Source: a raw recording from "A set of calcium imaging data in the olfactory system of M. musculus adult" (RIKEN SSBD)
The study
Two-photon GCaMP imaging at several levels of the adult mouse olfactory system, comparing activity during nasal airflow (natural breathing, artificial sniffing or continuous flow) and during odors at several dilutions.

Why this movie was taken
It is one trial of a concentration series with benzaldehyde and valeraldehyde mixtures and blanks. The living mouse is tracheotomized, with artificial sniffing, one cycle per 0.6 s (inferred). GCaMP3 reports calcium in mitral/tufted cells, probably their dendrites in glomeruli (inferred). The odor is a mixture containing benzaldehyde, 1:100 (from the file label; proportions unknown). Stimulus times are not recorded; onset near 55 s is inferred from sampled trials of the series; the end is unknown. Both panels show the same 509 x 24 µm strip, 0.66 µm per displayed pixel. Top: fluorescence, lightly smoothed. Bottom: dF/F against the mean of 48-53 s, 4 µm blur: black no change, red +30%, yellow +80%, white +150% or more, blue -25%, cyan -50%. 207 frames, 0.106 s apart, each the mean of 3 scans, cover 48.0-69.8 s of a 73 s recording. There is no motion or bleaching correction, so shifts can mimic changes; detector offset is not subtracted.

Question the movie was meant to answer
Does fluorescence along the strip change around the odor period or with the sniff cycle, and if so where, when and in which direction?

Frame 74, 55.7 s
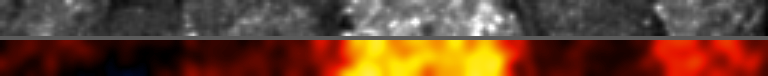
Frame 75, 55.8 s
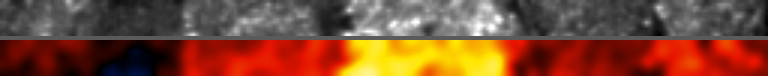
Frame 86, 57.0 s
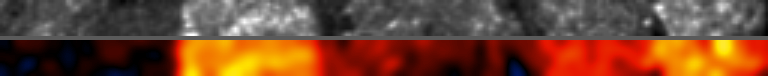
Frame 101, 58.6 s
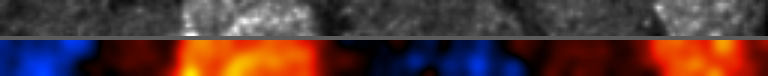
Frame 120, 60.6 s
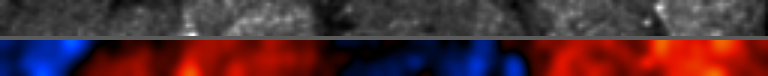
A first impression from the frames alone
The earliest, strongly activated glomerulus collapses within about one second, then stays silent below baseline while its neighbours keep firing. Seen: GCaMP3 rises from about 55.4 s, peaks near +95% at 56.0 s, is about +10-15% by 57.0 s and partly negative from 57.5 s to the end, without its earlier sniff ripple. Adjacent glomeruli remain high, so the stimulus has not vanished. Established: strong odor can cause receptor adaptation, presynaptic inhibition, feedforward inhibition or depolarization block. Inference: the fall below baseline and lost ripple suggest that ongoing airflow-driven activity is removed as well as the odor drive. According to the notes, the same glomerulus stays active for seconds at 1:2700, so the reversal may depend on concentration. Such a reversal would make the identity of the active glomeruli change with time at high concentration.

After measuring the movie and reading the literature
Strong odor silences one glomerulus after two sniffs
In the stronger of the two trials seen for each of two odor mixtures, one input unit of a mouse's smell center fired for one or two sniffs and then went quiet, losing even its normal response to airflow; the cause was not tested.

Two limits come first. Nothing here tests the cause: there is no sensory-axon, glutamate, voltage or drug recording of this glomerulus. And no dilution is repeated.

What is seen is secure. At benzaldehyde mix 1:100 the glomerulus right of the dark gap starts at 55.4 s, peaks at 56.0 s, is under baseline by 57.5 s and stays there to 69.8 s, where the excerpt ends. Its sniff ripple falls from 6.3% to 0.8%, then 0.6%, while two other glomeruli ripple more than before. All 12 tiles of the region fall below baseline; none is clipped. Pre-odor windows never went below 5.6% ripple. Motion, averaging and display do not produce this.

The silence is deep but the fall is small, at or just under the troughs of the earlier ripple. Loss of the airflow response would suffice.

Full collapse occurs in 2 of 4 odor trials, the stronger dilution opened in each series. Valeraldehyde 1:900 falls to about baseline but keeps its ripple; benzaldehyde 1:2700 keeps firing with each sniff, with adaptation; the blank shows nothing. Dilution and trial order are confounded within each series. In 2 of 2 valeraldehyde trials the glomerulus returns at about 62.3 s, after neighbours fall at about 61.7 s, and climbs over successive sniffs. Odor end is inferred from those neighbours.

I favour loss of sensory drive by receptor adaptation or spike inactivation, about 50%. Bulbar inhibition (30%) is weakened because visible neighbours are about as active at 1:2700, where this glomerulus is not silenced, but it is not excluded.

Several measurements went against my reading. The decay (about 0.5 s) is slower than a neighbour's fall at odor end (0.21 s), so an abrupt stop is not shown. The far-left glomerulus is also silenced at 1:100, ripple 15.2 to 1.0%, almost without prior excitation, which adaptation to strong drive does not explain. At 1:2700 there is a dip below baseline after odor, and at 1:100 no recovery within eight seconds.

The kind of event is known. The nearest paper I opened, PMC8059884, shows transients becoming adapting and less inhalation-coupled with concentration at the glutamate level. Lecoq and colleagues' title names peripheral adaptation at high concentration but could not be opened. PMC11908152 offers the inhibitory account; PMC8474650 reports on-and-off responses. What remains is loss of airflow ripple together with post-offset return, seen together in one trial. The probable source paper was unavailable and may plot it. The observation holds, a link to concentration is supported within these trials, and the mechanism is open.

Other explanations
1. Feedforward or lateral inhibition in the bulb, including presynaptic GABA-B (about 30%). For: neighbours strongly active; A is suppressed with little excitation; D returns after C falls; non-monotonic mitral/tufted glomeruli are attributed to it (PMC11908152). Against: in Bz 1:2700 the neighbours are comparably active (C +121%, right +89%, versus +78% and +95% at 1:100) yet D keeps firing. Unseen glomeruli could still inhibit it.
2. Depolarization block of the mitral/tufted cells themselves (about 8%). For: strong onset, silent floor, post-offset return. Against: block might be expected to keep calcium raised, but D is at or under the ripple trough. Not tested.
3. Receptor antagonism or inverse agonism by a mixture component (about 10%). For: proportions are unknown; A's suppression without excitation would fit this for A. Against for D: both series show it in order of dilution.
4. Focus, movement, bleaching or display (under 2%). Against: checks.

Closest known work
Nearest opened: PMC8059884. Glutamate onto mitral/tufted dendrites, 2 Hz artificial inhalation, three concentrations: sniff-by-sniff transients at low concentration become highly adapting at high, inhalation coherence falls, and suppressed mitral/tufted calcium usually goes with reduced glutamate. Left as new here: full silence with loss of the pre-odor airflow ripple (2 of 4 odor trials) and post-offset return (2 of 2 valeraldehyde trials), which I did not see in the passages read.
PMC6666444 (Lecoq, Tiret, Charpak 2009, 'Peripheral adaptation codes for high odor concentration in glomeruli'): tried, not in the open collection. Citing papers describe strong sensory-neuron adaptation at high concentration, low mostly unaltered. Probably the same phenomenon; whether it covers ripple loss or return is unknown to me.
PMC11908152 (opened): nearly half of mitral/tufted glomeruli respond non-monotonically to concentration, attributed to inhibition; the drop is a smaller response throughout, not rapid adaptation.
PMC8474650 (opened): mitral/tufted glomeruli, 28/500 with on and off responses, some polarity changes, not seen in input; no link to airflow drive in the passages read.
PMC4672005 (opened): mitral/tufted adaptation resembles reduced concentration.
PMC3578271 (opened): OFF responses in juxtaglomerular cells.
PMC7335155 (opened): antagonism between odors at sensory neurons.

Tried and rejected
Motion, focus, repeated frames, saturation: rejected. Black clipping making a false silent floor: rejected, 0 clipped pixels in D. Averaging of 3 scans (0.106 s) hiding ripple: rejected, since the same frames show ripple of 20% in C and 16% in E. The narrow strip or ROI averaging cancelling opposite subregions: rejected within the strip, 12 of 12 tiles fall; the glomerulus outside the 24 um strip was not seen. The 48-69.8 s excerpt hides earlier baseline and any recovery after 69.8 s, so 'stays silent' holds to 69.8 s only. Bleaching: rejected, D returns to high signal in two trials and the blank does not fall. Stimulus vanishing: rejected for 57-61.5 s. Active inhibition as a necessary reading: not supported. My own earlier reading that tau is set by the indicator: withdrawn, C falls faster. Silencing special to the first responder: not supported, A is silenced too. Loss of sniff ripple as a sign of silence by itself: unsafe, since C in Bz 1:2700 has little ripple after odor (2.5%) and the right glomerulus loses it while bright.

